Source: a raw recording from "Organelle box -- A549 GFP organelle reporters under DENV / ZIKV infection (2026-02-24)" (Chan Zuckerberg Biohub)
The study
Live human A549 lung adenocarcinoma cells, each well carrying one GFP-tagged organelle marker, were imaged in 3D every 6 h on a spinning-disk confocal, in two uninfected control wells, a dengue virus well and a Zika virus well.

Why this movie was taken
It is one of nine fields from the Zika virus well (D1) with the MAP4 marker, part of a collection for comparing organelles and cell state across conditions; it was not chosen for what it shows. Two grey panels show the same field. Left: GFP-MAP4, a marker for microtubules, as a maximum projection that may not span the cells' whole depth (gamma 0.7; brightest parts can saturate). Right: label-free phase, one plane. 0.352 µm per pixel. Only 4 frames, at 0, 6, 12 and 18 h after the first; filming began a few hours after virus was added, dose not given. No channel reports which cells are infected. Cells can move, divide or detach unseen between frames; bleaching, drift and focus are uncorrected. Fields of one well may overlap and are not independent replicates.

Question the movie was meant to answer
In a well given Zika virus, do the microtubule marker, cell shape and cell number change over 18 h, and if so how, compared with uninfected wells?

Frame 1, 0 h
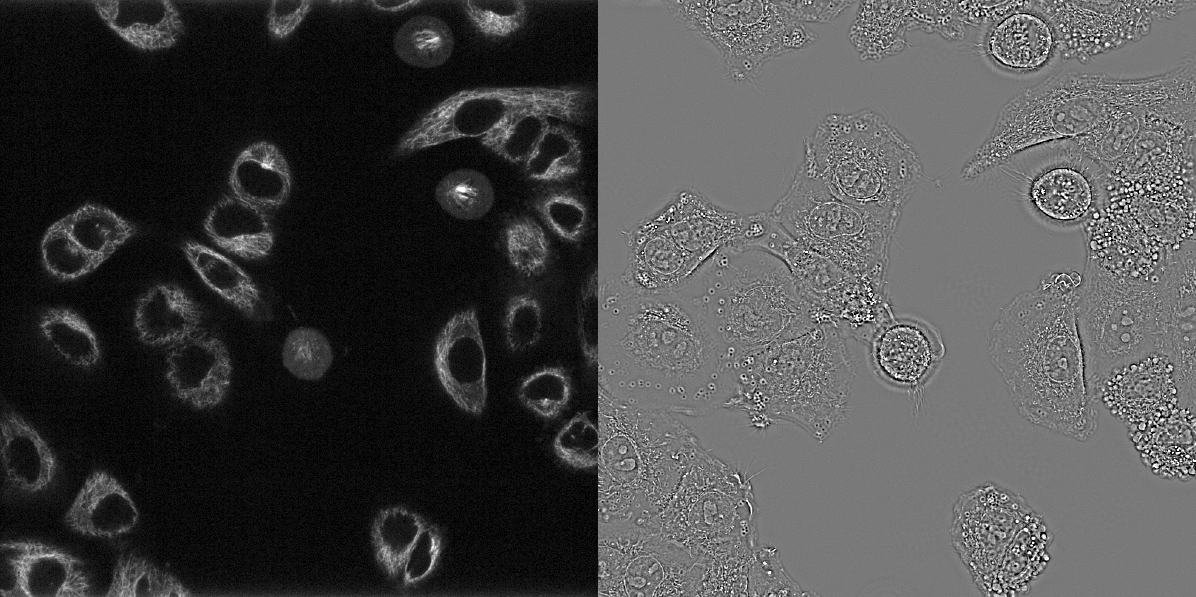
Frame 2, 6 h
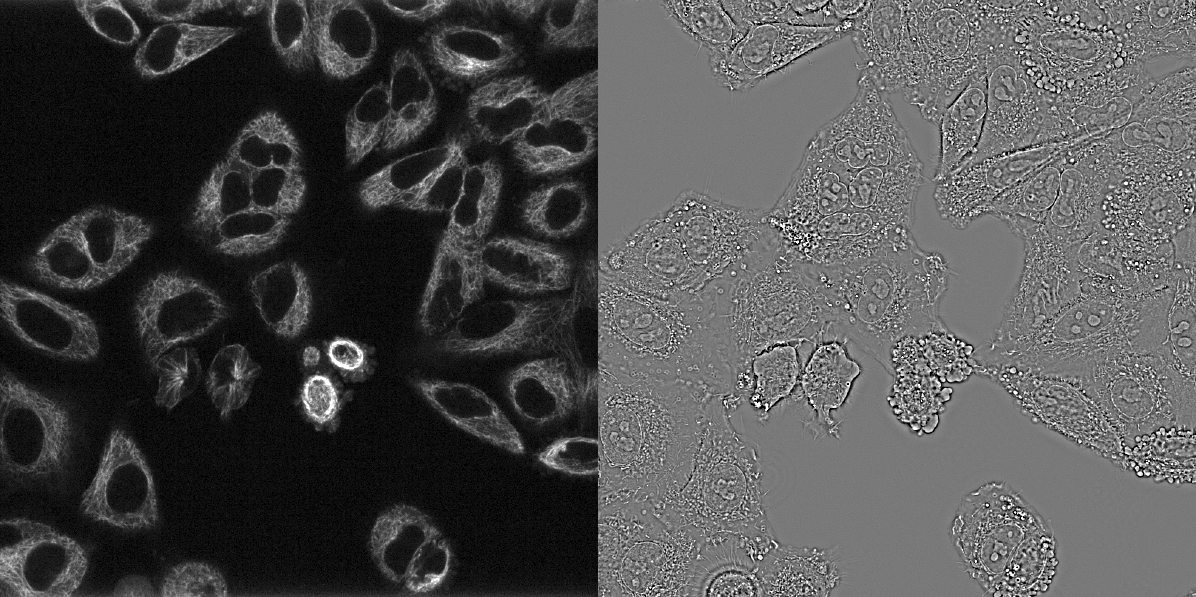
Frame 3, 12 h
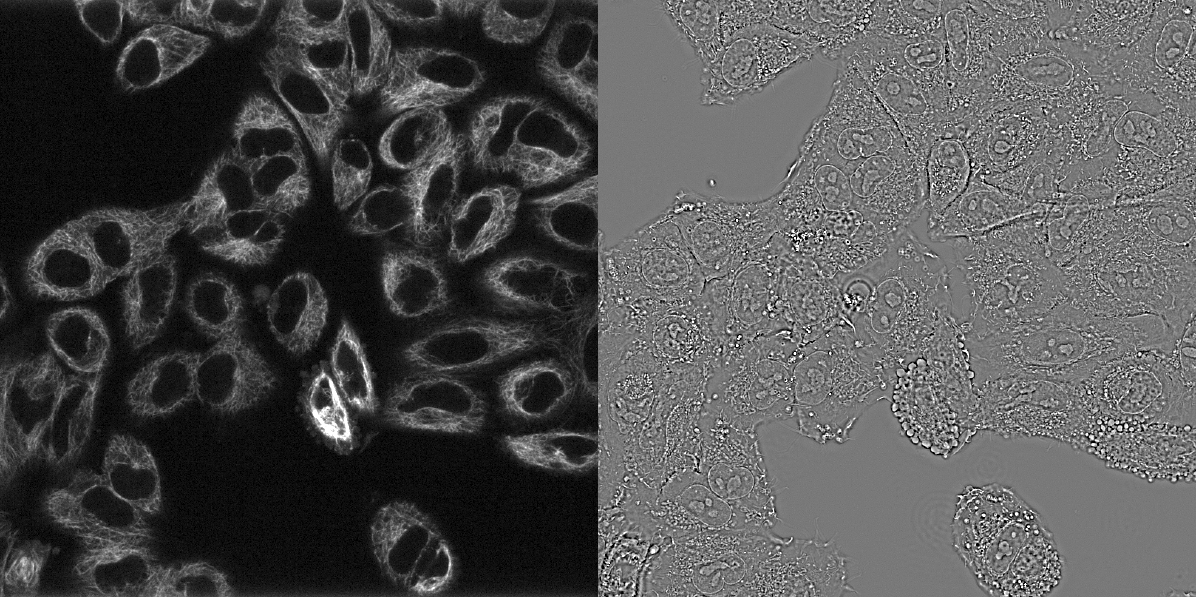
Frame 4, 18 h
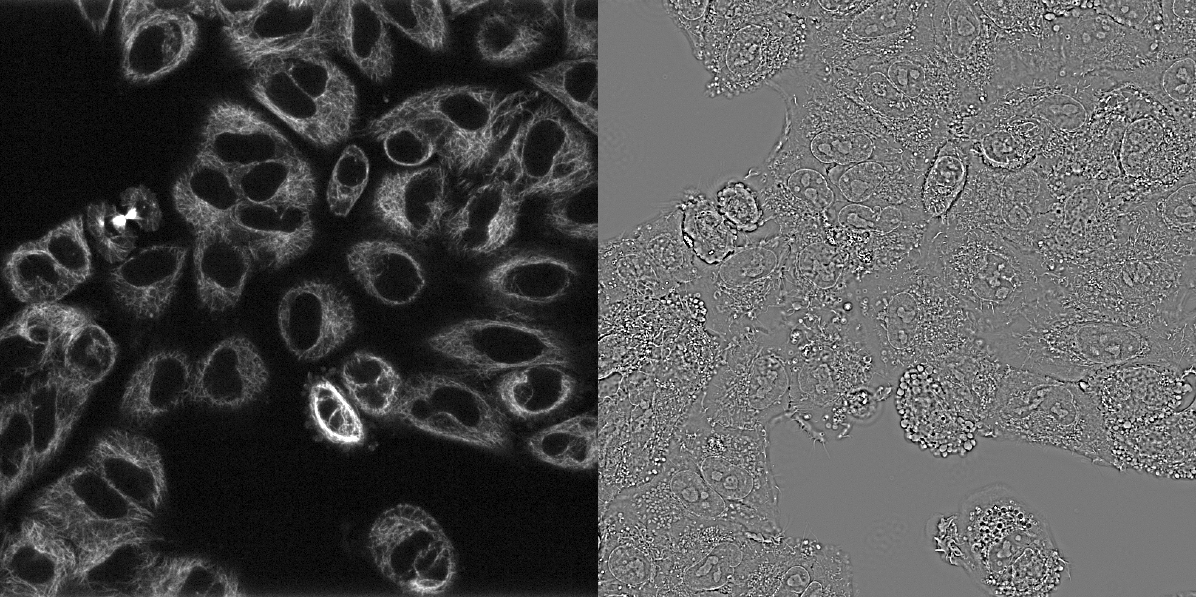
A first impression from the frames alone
Two neighbouring cells with intense MAP4 rings survive violent blebbing, then diverge. Frames: at 6 h both cells are shrunken and blebbing, with closed, very bright MAP4 rings and only weak MAP4 in the blebs. At 12 h both are elongated with filaments around nuclear voids. At 18 h one keeps a bright ring and beaded margin while its partner has dimmed to about neighbour level. Known: a peripheral microtubule ring forms in apoptosis, but apoptotic cells do not normally respread. Inference: this may be a reversible, apoptosis-like or post-mitotic stress state with stabilised, bundled microtubules, from which probable sisters recover unequally. Identity across the 6 h gaps is inferred.

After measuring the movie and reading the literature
Blebbing cell pair persists with microtubule rings
Two small, bubbling lung cancer cells with very bright microtubule rings were apparently still there 12 hours later, one still bubbling and one smooth; similar but dimmer bubbling cells also persist elsewhere, including one in an uninfected well, so neither a return from death nor a Zika effect is shown.

No test of cause could be run: there is no caspase, DNA or infection channel, no fast imaging and no raw z-stack. What follows is one pair in one field.

Where a mitotic cell stood at 0 h, two compact blebbing cells with closed, very bright MAP4 rings are present at 6 h, with a small ringless fragment. By 12 h both are larger, filamentous and have nuclear voids. At 18 h the lower keeps ring and bleb fringe; the upper is smooth and dim, though still a little brighter than typical neighbours. Neighbour brightness is steady from 6 to 18 h, so bleaching or display does not explain the divergence. That they are the same cells, and sisters, is inferred.

Is the ring only thickness? For the upper cell it may be: its summed signal (561, 569, 441) is within the range of isolated neighbours (268-661) while its peak halves. For the lower cell it is not enough: 816, 1212 and 1243, despite clipping. A maximum projection cannot tell more MAP4 from a different height or packing.

Are such cells special? I followed nine bleb-fringed cells: the pair, two more in this field, two in ZIKV_0, two in DENV_6 and one uninfected. At 18 h all nine spots hold a cell, seven still bleb-fringed and two smooth (this upper cell and a DENV_6 cell). They were picked by eye, partly for persisting, so this shows that persistence occurs, not how often. A fragmenting blebbing body in ZIKV_0 looks like real death. Against my ordinary reading, rings this bright did not recur: the followed uninfected cell reached 0.42 and late uninfected cells 0.57, against 0.78 in the ZIKV_0 pair and 0.99 here. The brightest four are in the Zika well, but that is one well with unknown infection, and dimmer blebbing cells lie in the same field.

I therefore commit, at about 60%, to non-apoptotic blebbing of compact, poorly spread, probably post-mitotic cells, with abnormal division and reversible apoptosis left open.

The record reports none of this and has no paper. The nearest paper opened, PMC5713361, describes a round microtubule network in dying, blebbing cells; PMC6170572 describes recovery of blebbing cells after a death stimulus; PMC6414319 and PMC10778383 describe non-apoptotic or subset blebbing. What remains is a single pair with a bright ring, long blebbing and unequal exit. The modest lesson is that ring plus blebs in one frame need not mean the cell is gone 12 h later.

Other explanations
1. Abnormal division (unequal or multipolar, fragment refused), about 13%. For: one mitotic cell, three GFP bodies at 6 h, two at 12 h, lower cell larger and brighter, more than one void in both cells at 18 h. Against: division unfilmed, no DNA channel; fragment's fate unseen.
2. Reversible apoptosis (anastasis-like), about 10%. For: shrinkage, blebbing, fragment, ring; the upper cell becomes smooth. Against: no caspase readout; filaments and nuclear voids; lower cell still blebbing at 18 h; blebbing persists in an uninfected cell.
3. Zika effect on microtubules or cell health, about 7%. For: the brightest ring-and-bleb cells, 4 of 4 (main pair, ZIKV_0 pair), are in the one Zika well, and the followed uninfected cell is dim. Against: four cells in one well, no infection readout, two Zika-well cells in the main field and both DENV_6 cells are in the lower range; an uninfected2_0 cell reaches 0.57.
4. Replacement by other cells, about 6%. For: 6 h gaps. Against: same place, number and exceptional lower-cell brightness at three frames, no debris pile.
5. Projection, focus or saturation as main cause, about 4%. For: projection adds overlying filaments and focus changes the ring (ZIKV_0 upper drops to 0.34 at 6 h). Against: phase shows blebs independently, neighbours are stable, clipping reduces the effect.

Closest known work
Nearest: PMC5713361 (opened, passages), review of the apoptotic microtubule network. Same: contracted, blebbing cells with a reorganised, round microtubule network. Differs: cells in execution-phase apoptosis; here a ringed pair persists and one spreads.
PMC6170572 (opened, passages), anastasis review. Same: recovery after shrinkage and blebbing. Differs: death stimulus then washout, caspase evidence; no microtubule result in the passages returned.
PMC6414319 (opened, passages), dynamic blebbing of stem cells that attach poorly, told from apoptotic blebbing by caspase and mitochondrial tests. Differs: cell type, passaging, no microtubules in passages read.
PMC10778383 (opened, passages): only a subset of HT1080 cells bleb, tied to vimentin, no striking microtubule difference. Differs: drug-induced, no ring.
PMC11891074 (abstract only): virus-induced microtubule cages; not tested here.
Left as new: one pair combining bright ring, blebbing over 6-18 h and unequal exit. Not found in a limited search.

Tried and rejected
Gain or display change as cause: rejected, neighbours stable. Compaction as the whole explanation: fails for the lower cell. Blebbing as sufficient for a bright ring: fails. Zika specificity: cannot be tested with one well and no infection readout. Two mitotic positions in a check were wrong, discarded and redone in a check. Automatic drift checks failed and are not used. Fixed-threshold bright components (57) are mostly ordinary perinuclear signal, so not a phenotype count; crops were inspected by eye (24 in a check). Phase standard deviation in discs does not separate bleb fringes cleanly (DENV_6 b 58.5 -> 38.1 and main upper 56.1 -> 38.1 fall, but bleb-fringed cells range 43-66) and is not used as a score. A check search refused, allowance spent.

